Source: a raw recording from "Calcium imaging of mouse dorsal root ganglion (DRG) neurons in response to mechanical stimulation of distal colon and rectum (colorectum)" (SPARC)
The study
The authors image dorsal root ganglia (DRG) still connected to the colorectum, ex vivo in warm Krebs solution, to characterise how colorectal sensory neurons respond to mechanical and chemical stimuli and where they lie in the ganglia.

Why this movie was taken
It is one of many recordings, across mice and T12 to S1 ganglia, collected to find neurons responding to stimulation of the colorectum. This is an S1 DRG from a female mouse, 15.7 weeks, saline group. VGLUT2-Cre drives GCaMP6f in sensory neurons (brighter when calcium rises); only a small share serve the colon. The stimulus, read from the file name, is probably graded distension (15 to 60 mmHg); onset times are not recorded. Top: widefield fluorescence, reduced in size. Bottom: the same field, aligned, showing each spot's rise over its baseline relative to its surroundings (black none, white 5%), lightly smoothed. It hides whole-field changes; focus shifts, movement or debris can light it up, and rings or crescents are probably dust. 175 frames cover about 35 s (timing inferred from this mouse's other recordings); one frame in 12 was kept, so brief events can be missed. Scale unknown. The recording was not chosen for its content and may be uneventful.

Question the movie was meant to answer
Do any neurons in this ganglion change their calcium signal during the recording, and if so, which, when and for how long?

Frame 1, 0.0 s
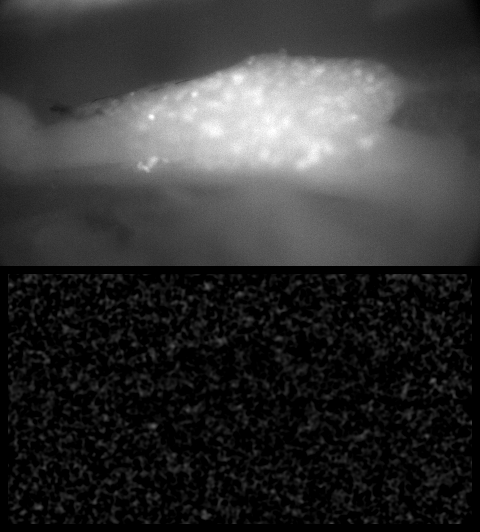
This S1 ganglion holds the cell bodies of sensory neurons whose axons split, one branch running to peripheral targets and the other to the spinal cord. The colorectal afferents among them are known to carry stretch-gated channels in their endings. Distending the gut wall depolarises those endings, and spikes travel to the ganglion, where they can invade the soma and open voltage-gated calcium channels. GCaMP6f then brightens within a fraction of a second, and in DRG somata it falls fast enough to separate spikes arriving at up to 4 per second (PMC6513768), so a burst should show as a rise that barely outlasts the firing. The distension, if that is the stimulus here, asks which few of these VGLUT2-lineage neurons serve the colorectum and at what pressure they respond.

For now the ganglion appears to be at rest. Its packed somata glow unevenly within a tapering body continuous with a nerve or root, but steady brightness mixes reporter expression, depth and resting calcium, so the brightest cells are not necessarily firing. The relative-change map shows only a fine mottle that extends beyond the ganglion, as noise would. One slightly stronger speck lies near the irregular bright cluster on the ganglion's lower margin; that cluster is probably damaged or autofluorescent material, and a tiny shift there could produce the speck. No neuron shows a convincing calcium rise yet.

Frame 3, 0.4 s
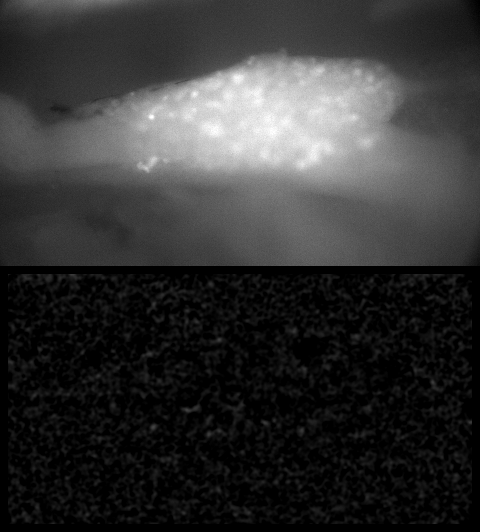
The ganglion stays at rest over these 0.4 s, with no soma showing a calcium rise that stands out from the noise. In comparable widefield recordings GCaMP6f resolves even single spikes in DRG somata (PMC6513768), so any colorectal afferents in this plane are probably silent. A lone spike could still fall between the kept frames, or come from a soma too deep to be seen.

Two faint features persist in the relative-change map while the mottle around them weakens, so they are probably not pure noise. The speck coincides with the irregular bright cluster on the lower margin and does not grow, which fits slight movement of that material better than a neuron responding. The thin, curved streak inside the ganglion is the rim of a ring of dust on the optics rather than a cell edge, so it says nothing about the neurons.

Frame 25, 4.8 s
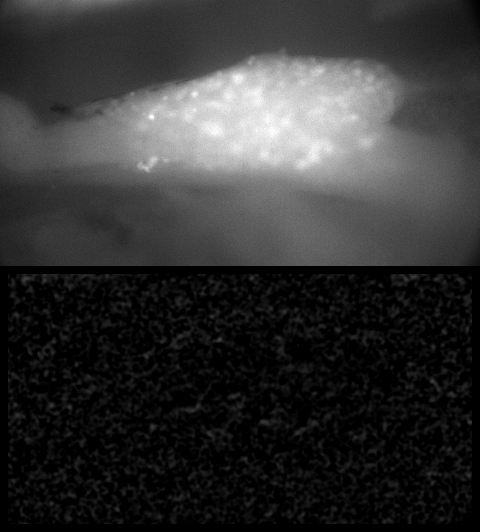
Most of the ganglion stays quiet, and no soma shows a strong calcium rise over these 4.4 s. The one possible response is a small spot at the ganglion's upper margin, which was already faintly present. It strengthens modestly to about 1.4 s, holds until about 3.2 s and is back near its starting level by about 4 s, without vanishing. A soma that fired a few spikes should clear within about a second, so this slow swell on a standing signal at the tissue edge suits a slight local shift better than firing.

The ganglion itself holds its position throughout, with none of the displacement that filling the colorectum might cause, so distension has probably not begun and this is best read as the resting state. The dust streak and the speck on the lower cluster also hold roughly steady.

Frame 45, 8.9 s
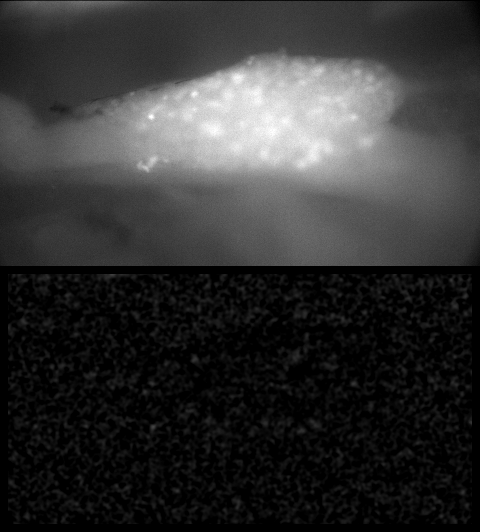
The ganglion shifts slightly between about 6.4 and 7.0 s and then stays displaced, the first lasting movement of the recording. Filling the colorectum could pull on it through the attached nerve, so a first, gentle distension step may have begun, although nothing in the movie reports pressure. No soma answers yet: every neuron stays within the noise for the first 2 s of the displacement. Any colorectal afferent in this plane therefore has a higher threshold, responds late or fires too little to show.

The other changes follow the shift. A faint, diffuse patch in the upper-middle ganglion beside an area of reduced signal strengthens after about 7 s, and the pairing suggests a displaced edge or an out-of-focus structure more than a calcium transient, which should rise and decay on one soma. The dust streak fades as the tissue moves beneath it. A pinpoint now lies on a small bright soma near the upper margin, but it is too brief and faint to count as firing.

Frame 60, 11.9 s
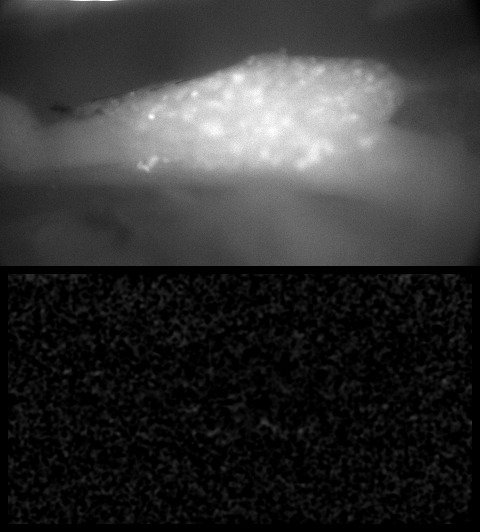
One small sensory neuron inside the tapering half of the ganglion probably fires a short burst, late in the displacement that began near 6.6 s. Its compact spot is faint from about 10 s, clear by 10.9 s, strongest at 11.1 to 11.3 s and nearly gone at 11.9 s. Its rise begins about 3 s after the ganglion moved, while the displacement barely changes, so calcium entering the soma explains it better than position does. The fade suits GCaMP6f, which follows DRG spikes within a fraction of a second (PMC6513768).

The ganglion slips back at about 11.5 s, ending nearly 5 s of displacement. That matches the 5 s pressure steps used in this kind of preparation (PMC6513768), so the movement probably marks one distension step and the neuron may be a colorectal afferent that recruits slowly. Its fade coincides with the return, however, so one burst cannot exclude a movement effect. The upper-middle patch, with its darker partner, and a fainter spot near the nerve end fade at the same time and are probably displacement.

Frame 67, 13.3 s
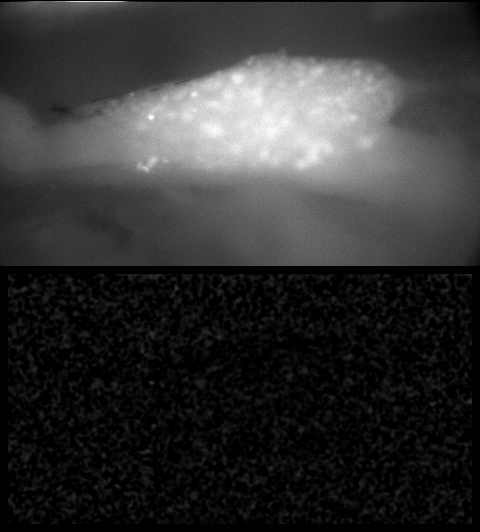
The ganglion rests for about 1.5 s and is then displaced again, much farther than before. The small neuron in the tapering half falls silent while the tissue lies near its original position, as an afferent relieved of stretch would. At 13.1 to 13.3 s the ganglion moves sharply, about three times as far as in the earlier displacement, which suits the start of a stronger distension step. The neuron's spot returns faintly by 13.3 s but is barely above the noise, so no response is established yet.

The one feature that outlasts the flicker, a faint elongated patch in the lower part of the tapering half until about 12.5 s, is the rim of a dust ring that shows when the tissue settles back over it. No other soma shows a calcium rise that builds and decays.

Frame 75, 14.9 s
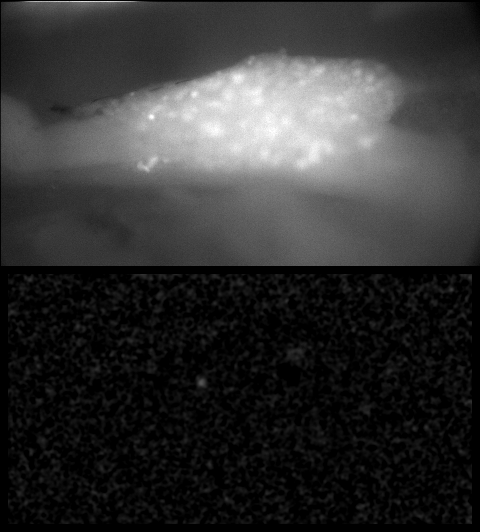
The small sensory neuron in the tapering half of the ganglion is probably firing again, shortly after the second and larger displacement. Its compact, rounded spot stays barely above the noise until about 14.3 s, is clear by 14.7 s and stronger at 14.9 s, in the same place as at 11.3 s. The ganglion holds nearly the same displaced position throughout, so the rise during a steady hold points to spikes opening voltage-gated calcium channels in the soma. The rise is still well below the 5% ceiling.

If the displacement marks distension, the same afferent has now answered two steps, and sooner after the onset of the stronger one. The upper-middle patch and its darker partner are also back, but they are present from about 13.7 s and do not climb with the spot, as a separate, displaced structure would behave. Whether the soma fades or fires again while the tissue stays still will show how far movement contributes.

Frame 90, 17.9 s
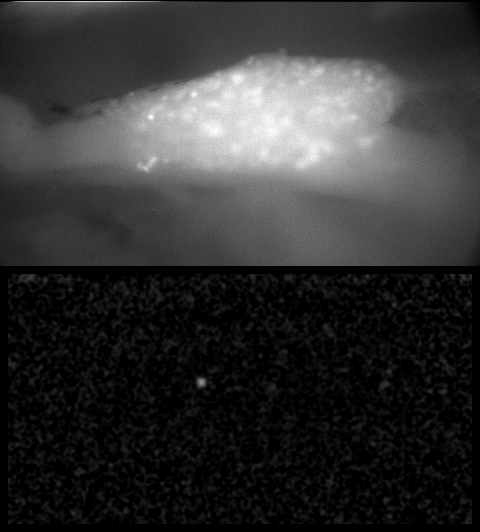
One small sensory neuron in the tapering half of the ganglion is now very probably firing in repeated bursts. Its compact spot peaks near 15.1 s, drops to less than half by about 15.6 s, recovers at 16.1 s, holds at a middling level and then climbs to its strongest yet at 17.9 s. The ganglion hardly moves during these swings, so they report calcium loading and clearing in the soma instead of a change of position.

A second small soma at the ganglion's blunt end brightens as the first one dips: it emerges by 15.3 s, peaks at 15.7 s and has faded by about 16.3 s, with a weaker return near 17.1 s. Because the two swing out of step, a shared shift cannot easily explain both, and this too is probably a neuron firing a burst. It showed no comparable response during the first, smaller displacement, so it may have a higher threshold. Lying at the tissue edge, it is less secure. Firing confined to the displacements would suit distension-sensitive afferents, but no pressure record confirms it.

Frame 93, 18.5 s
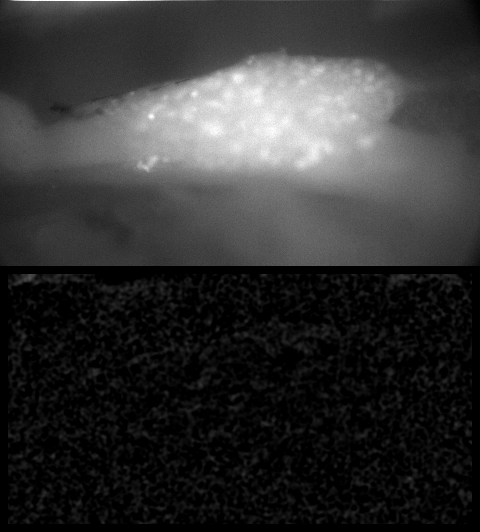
The small sensory neuron in the tapering half loses its calcium signal as the ganglion slips back, probably because the stretch driving it has been released. The ganglion returns toward its resting position at about 18.1 s, nearly 5 s after it was displaced, which again matches one pressure step. The spot is strong at 17.9 s, dimmer at 18.1 s, faint at 18.3 s and close to the noise by 18.5 s. Falling by half in about 0.4 s is not too fast for a soma clearing calcium here: the same spot dipped just as quickly near 15.5 s while the tissue held still.

The faint blunt-end spot fades alongside it. A diffuse band along the ganglion's upper margin and brightening at the field edge appear as the tissue settles, and belong to that movement. The coincidence means movement may sharpen the loss, but a neuron falling silent when distension ends is the simplest reading.

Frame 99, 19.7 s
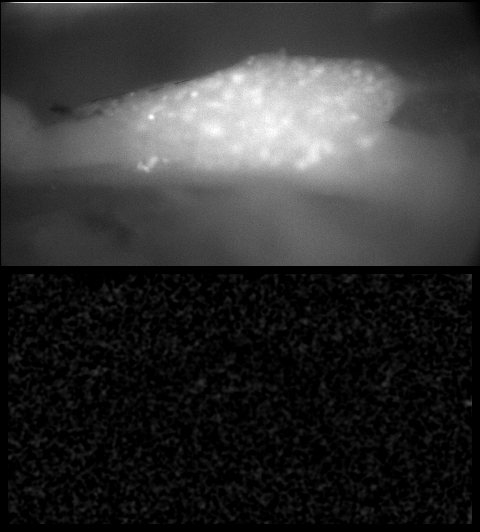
The ganglion rests near its original position and the small sensory neuron in its tapering half stays silent, with only a weak residue by 19.3 s. This is the second quiet gap, and like the first it falls between displacements, as expected of an afferent that fires only while the gut wall is stretched.

A third displacement then begins at about 19.5 s and is established by 19.7 s, when the aligned image steps and exposes blank edges. A weak smear returns at the neuron's place over the same moment, too faint to call a response yet. The band along the upper margin and the bright tissue at the field edge belong to the resting position and disappear with the step. The faint curved patch that lasts to about 19.3 s is a dust rim, not a cell. No other soma shows a calcium rise.

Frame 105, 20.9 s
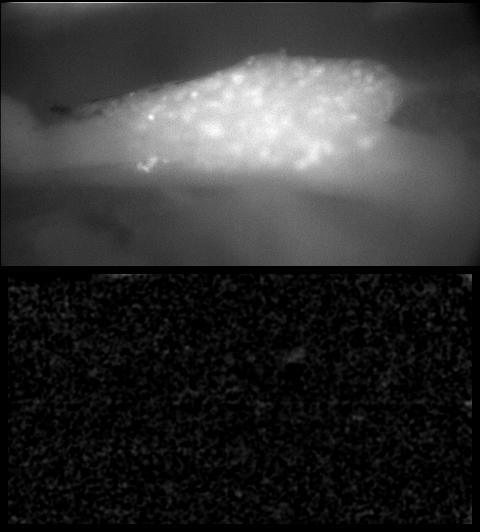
The small sensory neuron in the tapering half of the ganglion probably fires a brief burst as the third displacement begins, then pauses. Its spot rises from a faint smear at 19.7 s, is strongest at 20.1 to 20.3 s, weakens by 20.5 s and is lost in the noise by 20.9 s. It lies exactly where the earlier bursts did, and the ganglion stays displaced by almost the same amount throughout, so the fade reports calcium clearing after the spikes stop. A burst at onset followed by a pause would suit an ending that responds first to the movement of the gut wall.

The thin curved tail beside the spot is the rim of the dust ring, exposed whenever the tissue is displaced. The upper-middle patch and its darker partner return by 20.1 s and outlast the spot, as a displaced structure would. No other soma responds convincingly.

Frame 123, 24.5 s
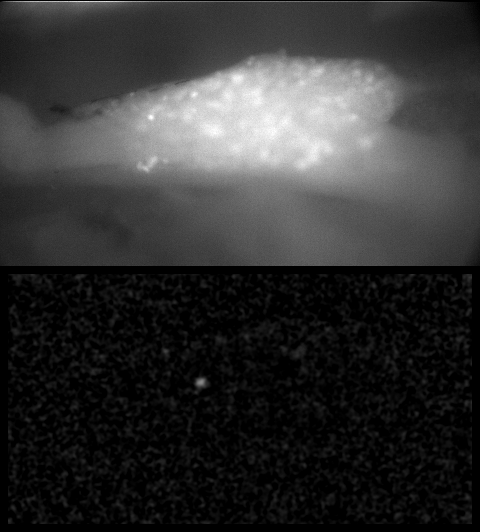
One small sensory neuron in the tapering half of the ganglion now fires in a sustained way, the recording's best evidence of activity. Its compact spot returns by 21.3 s, climbs past 22.5 s and reaches its strongest at about 24.1 s, roughly 3% above its surroundings and about ten times the noise, without moving. The ganglion is held at nearly constant displacement for this whole climb, so position cannot explain it; repeated spikes adding calcium faster than the soma clears it can. It is still bright at 24.5 s, just as the tissue starts to return.

The blunt-end soma is probably firing too. It flickers near 21.1 s, holds a plateau from about 22.3 to 23.9 s and is nearly gone by 24.5 s, slightly before the tapering-half neuron.

Activity that starts, builds and stops within a third displacement of about 5 s suits distension-sensitive colorectal afferents better than spontaneous firing, which would have no reason to keep to these periods. That link rests on the movement, since pressure is not recorded.

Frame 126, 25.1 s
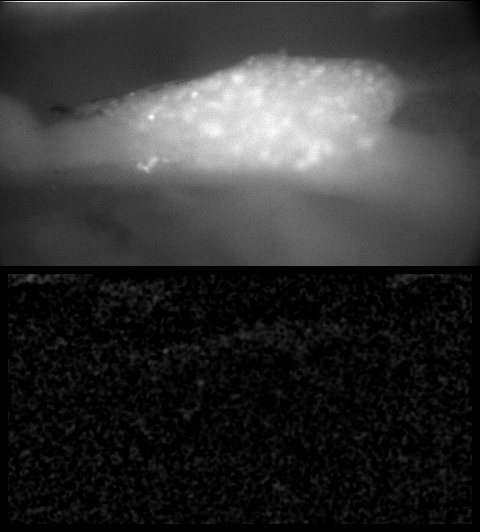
The small sensory neuron in the tapering half of the ganglion probably stops firing as the third displacement ends. The ganglion slips back between 24.3 and 24.5 s, nearly 5 s after it moved, and the spot then dims in order: strong at 24.5 s, slightly dimmer at 24.7 s, faint at 24.9 s and only a trace at 25.1 s, staying in place. The signal is still strong after the tissue has returned and then decays, which is the sequence expected when stretch is released, spikes stop and the soma clears its calcium. Halving in about 0.4 s fits how quickly GCaMP6f follows spikes in DRG somata (PMC6513768).

The band along the upper margin and the brightening at the field edge appear together as the tissue settles, as they did near 18.5 s, and mark the resting position. If relief of distension causes the return, this neuron has now fallen quiet three times with it.

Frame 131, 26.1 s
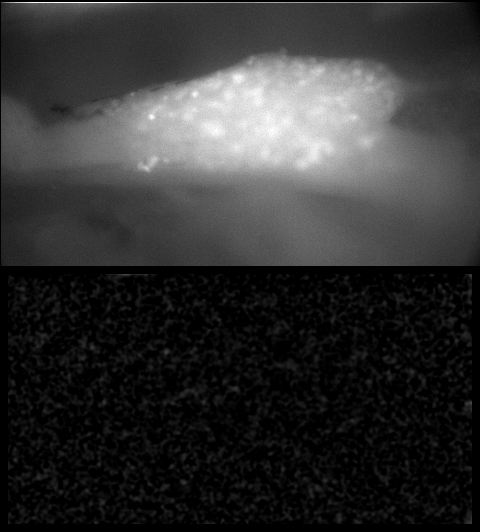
The small sensory neuron in the tapering half of the ganglion has fallen silent again during a third rest of about 1.5 s. Its last trace lingers to about 25.5 s and is in the noise by 25.9 s, so the whole fade takes a little over 1 s, as a soma clearing a modest calcium load would.

A new displacement then begins. The ganglion stays near its resting position to 25.9 s and steps away at 26.1 s, and the band along the upper margin and the brightening at the field edge, which belong to the resting position, disappear as it does. If the earlier displacements were distension steps, a further and possibly stronger one is now starting. No soma has responded at this first moment; only a faint elongated smear lies beside the neuron's place, where the dust ring's rim emerges as the tissue moves.

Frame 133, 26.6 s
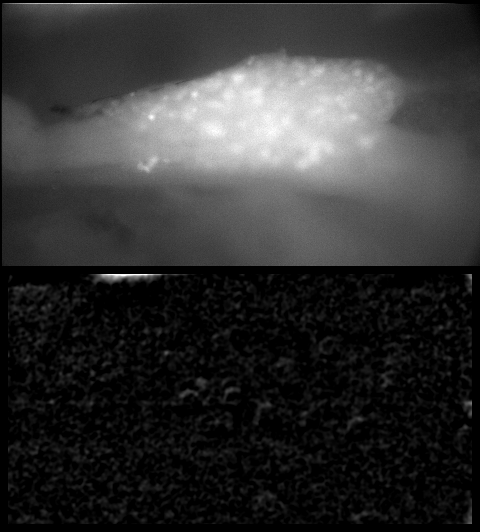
The ganglion is pulled to its largest displacement so far, and the small sensory neuron in its tapering half brightens at once. The tissue moves by 26.4 s about half as far again as in the previous two displacements, which would suit a stronger distension step. The small rounded patch that appears at 26.4 s and is clearer at 26.6 s lies exactly where this neuron fired before, and again it follows an onset. It is probably an onset burst, though still well below the 5% ceiling.

The thin arcs that appear together across the field are dust on the optics, not the rims of somata. They are parts of equal-sized rings, one of them lying off the ganglion, and they emerge because the tissue has moved relative to the camera. They therefore report the displacement and say nothing about calcium. A weak signal also begins at the blunt end.

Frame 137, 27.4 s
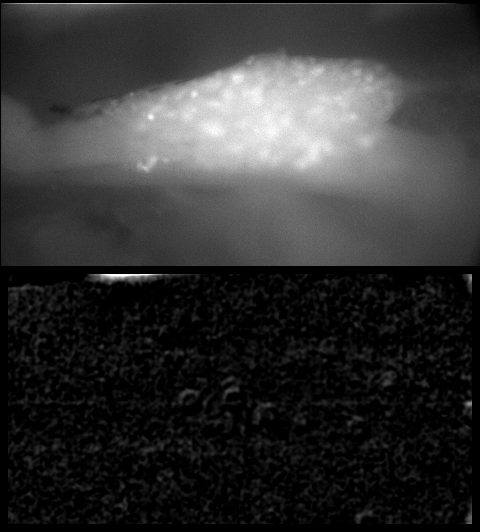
The small sensory neuron in the tapering half of the ganglion ends its onset burst while the tissue stays displaced. Its rounded spot is clearest around 26.6 to 26.8 s, fades by 27.2 s and is close to the noise at 27.4 s. The ganglion barely moves over this time, so the fade is probably calcium clearing from the soma after a few spikes, at the pace seen after its earlier bursts. A burst at onset followed by a pause repeats what it did near 20.1 s, as if its ending signals the change in stretch before any sustained firing.

The blunt-end soma does the opposite and strengthens slowly through 27.4 s. Two somata changing in opposite directions at a fixed position argue for separate neurons over a shared shift. The dust arcs persist because the displacement does.

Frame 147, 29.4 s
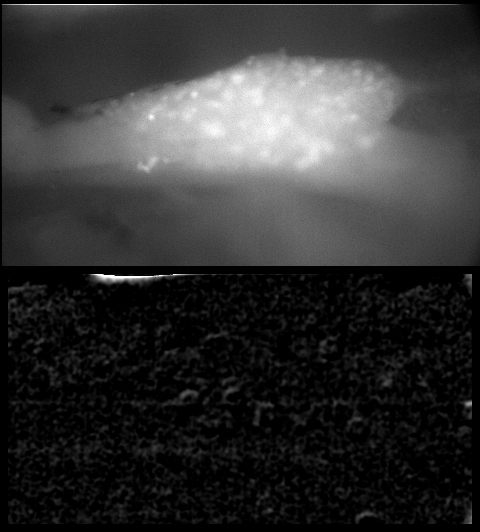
The small sensory neuron at the ganglion's blunt end is probably firing, and it now gives its strongest signal so far. Its spot builds from 27.4 s to a peak at about 28.2 s, falls by half by 28.8 s, dips near 29.0 s and recovers a little by 29.4 s. This soma was undetectable in the first displacement and weaker in the next two, so growing with each larger displacement would suit a higher-threshold afferent. The fall near 28.4 s coincides with a small further slip of the ganglion, so movement could contribute to that part.

The neuron in the tapering half stays silent until about 28.6 s and then shows only a weak return by 29.0 s. Its quiet during the largest displacement is unexpected for an afferent that follows pressure. It may have adapted, or the soma may have shifted out of focus. The dust arcs persist because the tissue stays displaced.

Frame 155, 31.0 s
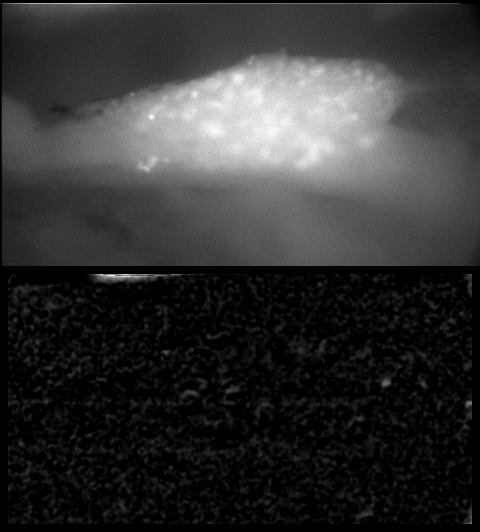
The sensory neuron at the ganglion's blunt end probably fires a second strong burst while the ganglion is held still. Its spot tightens by 30.2 s, is strongest at 30.4 to 30.8 s and remains clear at 31.0 s, in the same place as at 28.2 s. The displacement is essentially constant from 29.6 to 30.8 s, so the rise reports calcium in the soma and not a shift at the tissue margin. Renewed firing late in the largest displacement would suit a high-threshold afferent still driven by stretch.

The neuron in the tapering half also flickers, with weak rises near 30.0 and 30.8 s, out of step with the blunt-end cell. At 31.0 s the ganglion begins to return, and the dust arcs and field-edge brightening weaken with it. A pinpoint near the upper margin of the tapering half also persists from about 30.0 s, but is too small and faint to call a soma.

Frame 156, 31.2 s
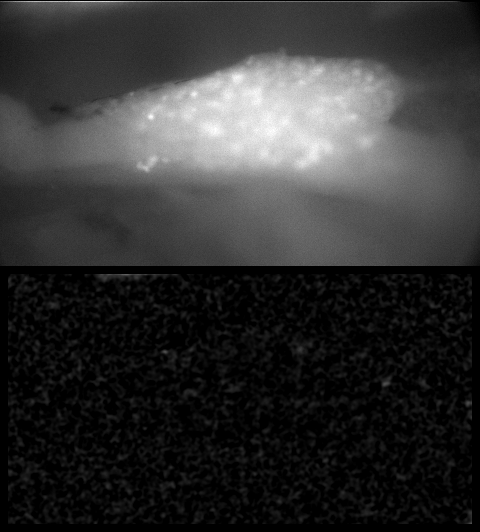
The ganglion is released toward its resting position within about 0.2 s, and the small neuron at its blunt end starts to lose its calcium signal. The fourth displacement has lasted about 5 s, like the earlier ones. The dust arcs nearly vanish, the field-edge brightening collapses and the blank strip beside the nerve end closes, all because the tissue has moved back.

The blunt-end spot stays in place through the return at more than half its recent strength. A signal made only by displacement should have gone with the arcs, whereas a soma still clearing calcium after its last spikes would dim like this. The spot is drawn into a slanting streak, so movement at the tissue margin still distorts it, and one frame cannot show whether it is decaying. The tapering-half neuron is back in the noise. The pinpoint near the upper margin survives but stays too small to identify as a soma.

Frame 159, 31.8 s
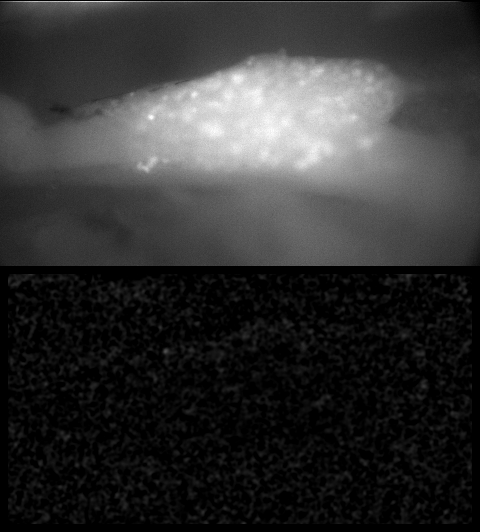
The sensory neuron at the ganglion's blunt end falls silent after the fourth displacement, probably because the stretch has been released. Its signal does not vanish at once: it drops to about a third of its 31.0 s level by 31.4 s, is close to the noise by 31.6 s and gone at 31.8 s. That fade of about half a second resembles the one seen in the tapering-half neuron after 24.5 s, and is within the speed at which GCaMP6f follows DRG spikes (PMC6513768). A slight shift at the tissue margin may add to it.

The pinpoint near the upper margin of the tapering half behaves differently. It stays in place through the settling and is slightly rounder at 31.8 s, although the stretch has apparently ended. A faint band along the same edge appears by 31.4 s and persists, so a lasting offset of the margin is more likely than a loaded soma. The rest of the ganglion is quiet.

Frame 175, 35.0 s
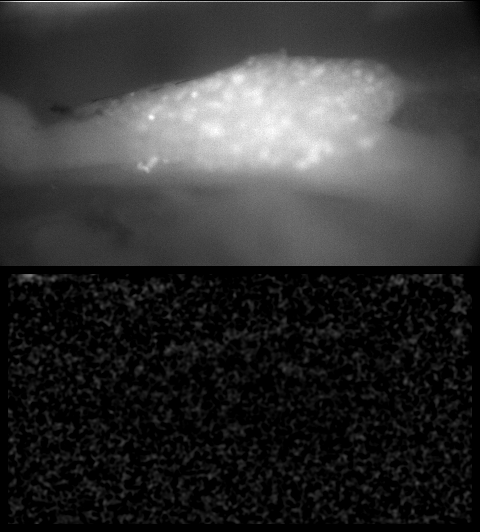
The ganglion ends the recording at rest, with both responding neurons silent and no further displacement. The pinpoint on its upper margin weakens by 32.4 s, returns at 32.8 s and is clearest near 33.3 s, when a fainter neighbour appears. By 34.0 to 34.4 s both lie within a band along the same margin, and at 35.0 s only a faint trace of that band remains. A soma clearing calcium should fade alone and in place, whereas a slowly shifting margin would brighten several cells along it, as here. The mottle is stronger everywhere at 35.0 s, so a weak remaining signal could be hidden.

Across the 35 s the ganglion was displaced four times for about 5 s each, probably by four distension steps. The small neuron in the tapering half fired within all four, most strongly in the third and weakly in the fourth. The blunt-end neuron fired in the last three, most strongly in the fourth. Both were silent before the first displacement and after the last. They are probably colorectal afferents, though the link rests on movement because pressure was not recorded.

